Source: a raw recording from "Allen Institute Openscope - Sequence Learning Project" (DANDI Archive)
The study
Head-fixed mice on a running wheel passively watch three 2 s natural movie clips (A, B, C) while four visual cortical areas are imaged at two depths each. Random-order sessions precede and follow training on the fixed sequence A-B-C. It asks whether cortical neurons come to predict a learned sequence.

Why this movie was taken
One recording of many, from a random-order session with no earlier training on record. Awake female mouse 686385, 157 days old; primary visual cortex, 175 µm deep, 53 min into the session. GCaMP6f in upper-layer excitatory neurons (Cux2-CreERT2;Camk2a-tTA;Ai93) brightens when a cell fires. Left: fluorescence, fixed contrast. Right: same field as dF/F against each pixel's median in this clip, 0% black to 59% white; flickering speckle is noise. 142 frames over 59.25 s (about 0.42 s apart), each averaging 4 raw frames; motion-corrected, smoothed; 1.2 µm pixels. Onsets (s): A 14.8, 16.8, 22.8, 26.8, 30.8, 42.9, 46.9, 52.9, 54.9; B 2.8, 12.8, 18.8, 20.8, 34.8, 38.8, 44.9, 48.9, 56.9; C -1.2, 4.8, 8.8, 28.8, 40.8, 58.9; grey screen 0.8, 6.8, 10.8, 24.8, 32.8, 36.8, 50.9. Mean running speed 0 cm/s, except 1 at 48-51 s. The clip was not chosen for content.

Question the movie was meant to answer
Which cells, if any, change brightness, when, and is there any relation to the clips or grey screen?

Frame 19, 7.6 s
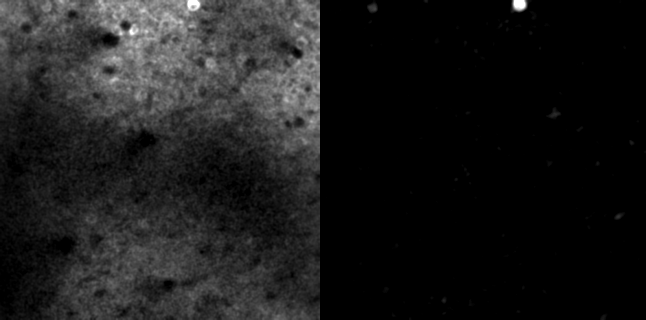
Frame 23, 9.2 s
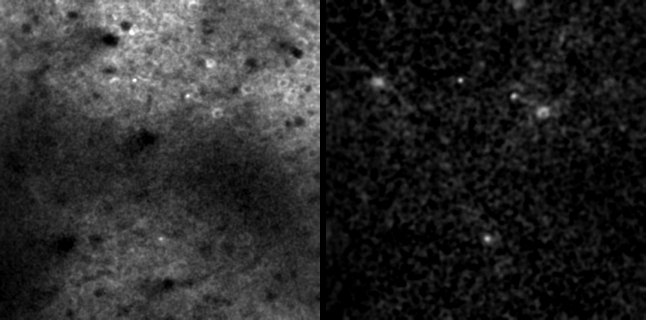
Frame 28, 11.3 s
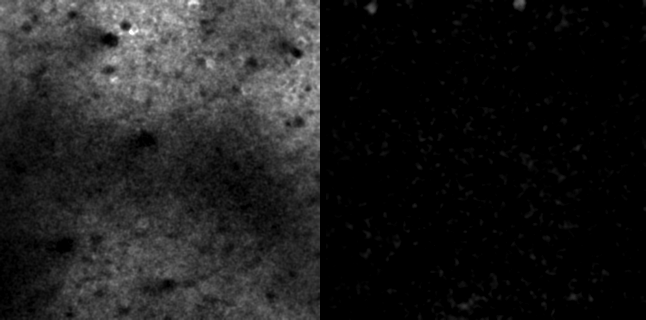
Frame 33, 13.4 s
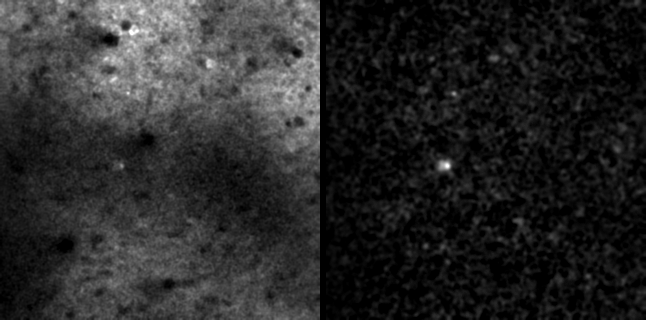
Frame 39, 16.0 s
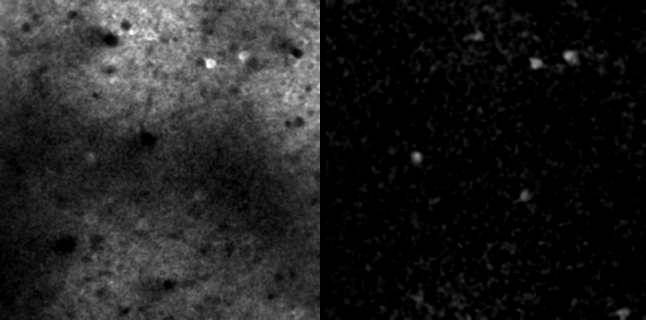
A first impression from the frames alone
A soma fires in grey after all three clips, with very variable duration and one complete failure. Seen: this soma is raised in six of seven greys, after A, B and C, reaching a high signal 0.4-1.0 s in, but fails at 33.6-34.0 s. Its response lasts under 1 s after B at 37.4 s, but spans most of the grey after B at 51.3-52.9 s, so the preceding clip does not set its duration. From the onset list, the longest response follows six clips since the last grey and two short ones (11.8 and 37.4 s) follow one clip. The failure after three clips, and a shorter response after six at 25.6 s, show that clip count alone cannot explain it. Inference: it may signal grey, clip offset or omitted motion, gated by arousal or stimulus history, perhaps through release from inhibition. The longest response follows slight running. A cell marking the absence of a clip would matter for a prediction study.

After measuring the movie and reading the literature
One visual-cortex cell fires at blank grey screens
In one minute of recording from an awake mouse, one cell in primary visual cortex brightened in all seven blank grey periods (five strongly, one moderately, one very faintly), whichever film clip came before, and it also flashed during at least two clips.

What cannot be tested comes first: luminance of clips and grey, pupil and eye position, the rest of the session, and the same cell a week later (out of frame, no greys). The cause therefore stays open.

What is seen is one soma, cut by the top border of this V1 field, that brightens in 7 of 7 greys after A, B and C: five strongly, one moderately, one very weakly. Across 29 slots AUC is 0.97 (p=0.00002) and 0.89 on unsaturated edge pixels (p=0.0007). It is the only one of 33 candidates to do so. Motion stays within 0.15 px and neighbouring border strips do not share the timing. Averaging, smoothing and baseline removal cannot produce locking to stimulus labels; display clipping does distort size and duration.

Three parts of the first reading change. The 'complete failure' at 33.6-34.0 s is a very weak response: its corrected rise exceeds 15 of 15 comparison clip slots with five different surrounds, and a soma-shaped score exceeds all 76 quiet frames except two flashes during B. Against this, the uncorrected rise is exceeded by those two slots and the edge pixels show nothing above noise. Duration is confounded: raw widths run from 0.8 to 2.2 s, but 96-98% of the cell is at display maximum in the two largest responses, and on edge pixels six of six measured greys are one or two frames wide and differ mainly in size. And the cell is not exclusive to grey: it flashes clearly in two, perhaps three, of nine B clips; on edge pixels these match or exceed three of the greys.

The reader is right that the preceding clip does not set duration, and clip count is unproven (raw p=0.35; edge pixels p=0.08). The two fastest rises both follow B, only a lead.

My inference is an offset or low-contrast-preferring response with variable gain. The nearest paper opened, PMC7591255, screened Cux2 cells for lower responses to gratings than to grey and says such cells are long reported at 1-5%. Left as new is only this cell's clip-to-grey behaviour. Gain variability in V1 is reported. A prediction signal is unlikely without training and with random order; most excitatory cells in trained mice showed little omission activity, though omission signals in excitatory populations are reported. Four other movies with greys gave no such cell. The record does not report this.

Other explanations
1. Image motion or border artefact: about 0.01. For: the border cuts the cell. Against: shifts <=0.15 px, no correlation, silent neighbouring strips.
2. Chance coincidence of spontaneous activity: about 0.01. For: only seven greys; the flashes in B look spontaneous. Against: p=0.00002 (0.0007 on edge pixels), and AUC above the maximum-AUC null over 33 candidates.
3. Omission / prediction error for a missing clip: about 0.05. For: fires when no clip appears. Against: random order, no A-B-C training on record, 7 of 29 slots grey, and two clear flashes during B.
4. Stimulus-history gain (clips since last grey), as a modifier: about 0.15. For: edge-pixel area, Spearman 0.77, p=0.08; largest response follows six clips. Against: raw Spearman 0.47, p=0.35, n=6; the weakest follows three clips and a near-maximal one follows two.
5. Arousal or running gating: cannot tell. For: slight running (1 cm/s) at 48-51 s around the 49.6 s flash and before the largest response. Against: running is 0 in all other bins, where size still varies from very weak to saturating.
6. Eye movement or blink at grey onset: cannot tell, no eye data.

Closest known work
Nearest: PMC7591255 (passages read). Same: V1 two-photon GCaMP6f including Cux2 layer 2/3 cells, testing for cells whose mean grating response is below blank grey; states suppressed-by-contrast neurons are long reported at 1-5% of neurons (here 1 of 33 active candidates). Differs: gratings, VIP cells the main source, no clip-to-grey step. Left as new: only this one cell's clip-to-grey behaviour and its size spread.
PMC7043888 (passages read). Same: layer 2/3 GCaMP6f, grey replacing images. Differs: trained task; most excitatory cells showed little omission activity.
PMC11787536 (passages read): omission signals in VIP and excitatory cells; differs by training, regular timing and population analysis.
PMC8397750 (passages read): V1 movie responses vary in gain; differs by studying movie episodes, not grey.
PMC12893793, PMC11933010, PMC7237886, PMC10335829 (passages read): nothing matching found in what I read.
PMC9072422 (abstract only): ON/OFF domains in mouse V1, relevant to an OFF reading.

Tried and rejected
Motion and border shift; field-wide brightness (global mean r=0.05 and falling at six of seven greys); clip count as a proven driver; 'complete failure'; the same cell a week later (out of frame); similar cells in four movies (none above null; the screen recovers the main-movie cell). Could processing have made it? Four-frame averaging (0.42 s) and smoothing blur onset times but know nothing of stimulus labels, and cannot make grey locking; 8-bit clipping does distort size and duration; the per-pixel median baseline can only shift levels; the 9 px crop cuts the soma; a 59 s excerpt limits the claim to this minute.

